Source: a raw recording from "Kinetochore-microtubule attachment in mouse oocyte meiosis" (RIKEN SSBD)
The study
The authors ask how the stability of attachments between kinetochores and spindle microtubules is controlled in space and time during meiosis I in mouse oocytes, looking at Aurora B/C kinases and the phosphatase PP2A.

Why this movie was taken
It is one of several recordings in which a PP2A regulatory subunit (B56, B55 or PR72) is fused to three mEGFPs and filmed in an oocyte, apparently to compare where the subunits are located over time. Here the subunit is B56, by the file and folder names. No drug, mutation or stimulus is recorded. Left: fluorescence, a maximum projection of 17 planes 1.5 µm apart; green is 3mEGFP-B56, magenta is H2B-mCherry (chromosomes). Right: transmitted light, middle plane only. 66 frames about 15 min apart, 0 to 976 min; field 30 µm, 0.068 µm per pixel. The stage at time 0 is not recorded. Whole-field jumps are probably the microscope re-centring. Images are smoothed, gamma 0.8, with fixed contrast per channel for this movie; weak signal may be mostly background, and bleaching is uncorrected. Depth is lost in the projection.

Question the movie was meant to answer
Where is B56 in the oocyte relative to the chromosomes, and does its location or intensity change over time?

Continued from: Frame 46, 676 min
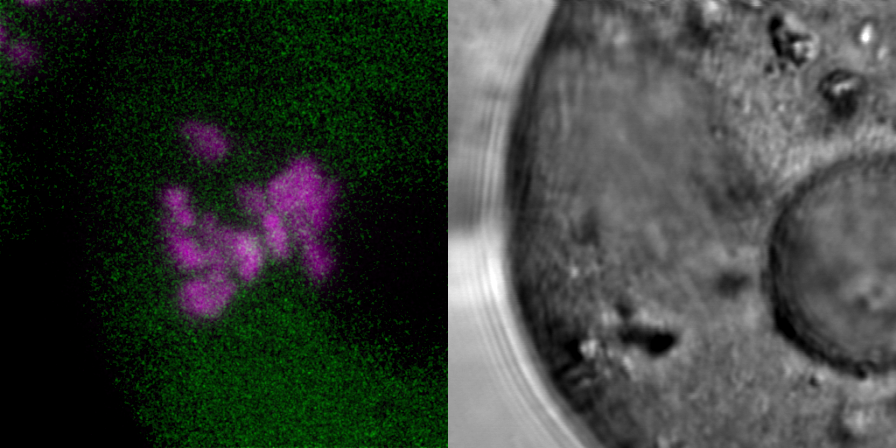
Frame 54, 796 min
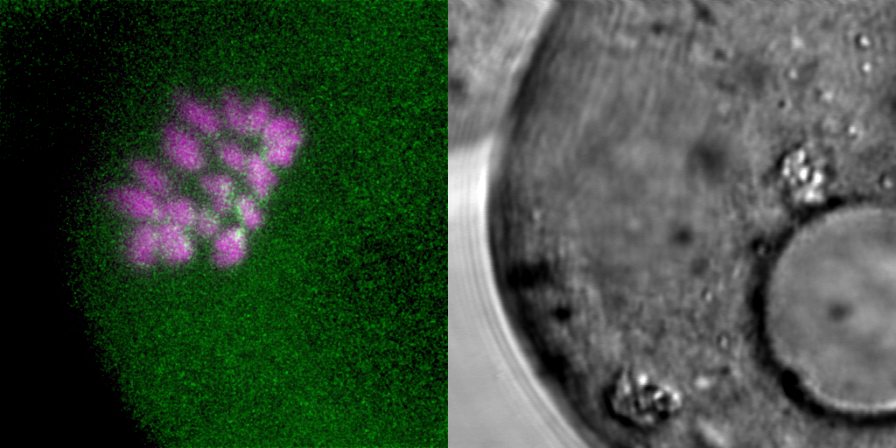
The oocyte is still in what is probably prometaphase II, but its chromosomes are becoming more ordered and B56 is returning to them, probably at kinetochores or centromeres. The crowded cup of 676 min is replaced by about 17 distinguishable bodies, probably sister-chromatid pairs. By 736 min several lie parallel, and at 796 min many share an oblique long axis in loose rows, suggesting that a common spindle is orienting them. The outlier still visible at 751 min has no clear counterpart by 781 min, so it probably joined the group. The array remains about 13 by 12 µm, so ordering has not produced a tight plate.

From 721 min, 3mEGFP-B56 foci recur at chromosome edges, tips and gaps between neighbours, four to ten per frame where chance would give about one. B56 also coats the chromosomes more broadly, at almost 1.5 times the level of nearby cytoplasm. Both persist as the diffuse signal rises and falls with illumination, favouring local binding, which shugoshin or BubR1 could support.

Separate H2B-mCherry bodies in the polar body until 736 min suggest that its chromosomes had not re-formed a nucleus.

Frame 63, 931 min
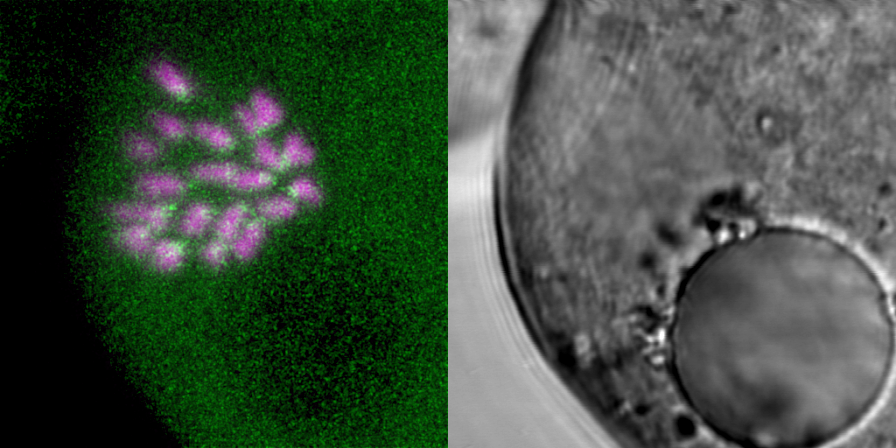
The oocyte appears held in prometaphase II, keeping its sisters paired, while its chromosomes recruit more B56. By 931 min about 20 bodies can be distinguished, the number expected if sister chromatids are still joined. They remain spread over about 14 by 14 µm after repeated rearrangement, so there is no net congression into a narrow plate. A tilted or face-on plate could also look this broad, although streaks running roughly along the cortex suggest a spindle lying largely in view. Many central chromosomes now lie across these streaks, as arms might when sister kinetochores face opposite poles.

One chromosome protrudes at 886 min, separates by 901 min and then shifts about 3 µm toward the cortex, suggesting an unstable or unbalanced attachment.

3mEGFP-B56 foci were already widespread at 856 min and are so again at 931 min, including one at the separated chromosome's inward tip; the dimmer count between them coincides with weaker illumination. Signal over the chromosomes as a whole has reached about 1.7 times that of nearby cytoplasm. Terminal foci suit telocentric centromeres, where PP2A could oppose Aurora B/C or protect cohesin, while the broader signal may include chromatin binding. Neither requires alignment.

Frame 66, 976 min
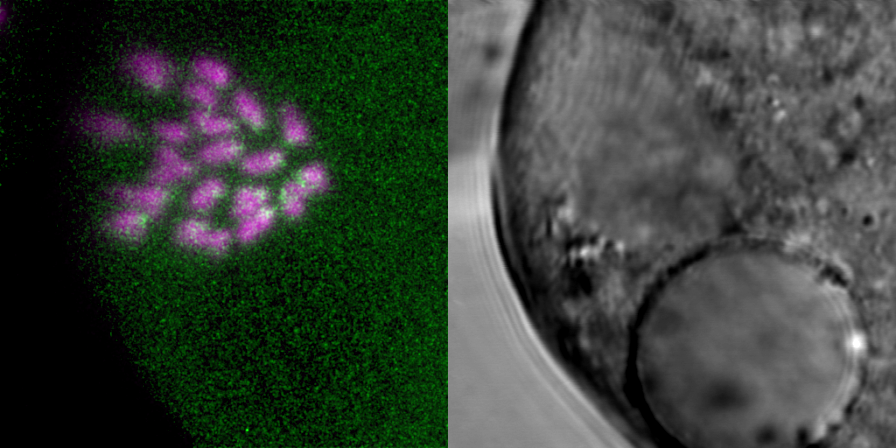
The oocyte ends the recording still holding its chromosomes in a prometaphase II-like array, with no sign of sister separation or a compact plate. About 20 bodies remain distinguishable at 976 min. A second one has moved off toward the cortex: its gap to the nearest neighbour widened from about 2.5 µm at 931 min to 5 µm at 961 min, then closed slightly. Meanwhile other chromosomes rose alongside the earlier outlier. These slow shifts suggest that some attachments are still unbalanced. Emi2 normally holds mouse eggs at metaphase II, so the absence of anaphase is expected, but the poor alignment is not.

3mEGFP-B56 foci persist between and at the tips of chromosomes, most clearly on the vacuole side, over a broader chromosomal signal about 1.7 times that of nearby cytoplasm. The two cortical outliers now lack clear foci; weaker illumination or their depth may hide them, since the H2B-mCherry of one is blurred. Across the movie, B56 gathers at probable kinetochores or centromeres through prometaphase I, leaves them at anaphase, moves to the probable central spindle and midbody, then returns to the chromosomes in meiosis II.

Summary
Chromosome segregation in meiosis I requires paired homologues to attach to opposite spindle poles. Aurora B/C releases attachments, and PP2A can oppose it wherever subunits such as B56 bring it. The oocyte began in prophase I arrest with B56 largely outside the nucleus. By 15 min B56 flooded the nuclear region, and by 30 min the chromatin had condensed. Bivalents separated by 90 min, formed a belt-like array around 165 min, and kept exchanging between plate and flanks until about 330 min. Faint 3mEGFP-B56 foci first exceeded background at about 165 min and grew to some 20 to 35 at bivalent tips by 255–330 min. Anaphase I came by 345 min, when H2B signal in view halved, the foci vanished and B56 appeared on the probable central spindle. An intense B56 bar, probably the midbody, was present from 451 min, with a polar body beside it. The retained chromosomes scattered, then gathered into a 12–14 µm array. B56 rose broadly over them from about 616 min and in foci from 721 min, without a tidy plate or sister separation. No spindle or kinetochore marker was imaged, so attachment states are inferred.

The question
Largely yes for location. B56 is mainly diffuse and cytoplasmic, low in the nucleus at 0 min, and forms no foci above background through 135 min. Foci then accumulate during prometaphase I on bivalent tips and opposite edges, fitting kinetochores or centromeres, on aligned and unaligned bivalents alike. They disappear in one step at anaphase and return in meiosis II, when B56 over the chromosomes also reaches about 1.7 times the nearby cytoplasm. A B55 oocyte examined the same way shows no such foci and no midbody bar. The effect varies between oocytes: one B56 replicate has weak meiosis I foci and a similar meiosis II rise, while two others show neither clearly. Intensity over time is less certain. Jumps in diffuse B56 follow the transmitted light closely, so they are mostly illumination, and depth varies. The movie cannot separate kinetochore from centromere, show PP2A activity, or establish that B56 stabilises attachments.

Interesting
1. The meiosis II chromosomes never formed a compact plate during about eight hours. Two other B56 oocytes are also untidy, while a third makes a more compact array beside a similar smooth sphere, so that sphere is unlikely to be the cause. Expression, imaging stress or a tilted spindle could be. I am confident of the spread, not the cause. Film uninjected and low-expression controls with labelled tubulin, then test cold-stable attachments.

2. B56 left the kinetochores or centromeres within 15 min as it appeared on the probable central spindle, then stayed intense at the probable midbody from 451 to at least 586 min. It may help complete cytokinesis, or simply be trapped there. The accumulation is clear and recurs in other B56 oocytes; its function is unknown. In other cells B56 works with KIF4A at the central spindle (PMC7108865). Stain endogenous B56 with midbody markers, measure FRAP, and test a B56 mutant that cannot bind its LxxIxE-motif partners.

3. The last obvious outlier joined by 330 min and anaphase followed by 345 min, with little metaphase pause. Three other B56 oocytes reached anaphase about 30 to 75 min later; one held an ordered plate for more than two hours, so B56 expression does not always shorten the pause. Checkpoint silencing may be quick, or tolerate late alignment. Confidence is low, from few oocytes at 15 min sampling. Compare expression levels using Mad2 and securin reporters.

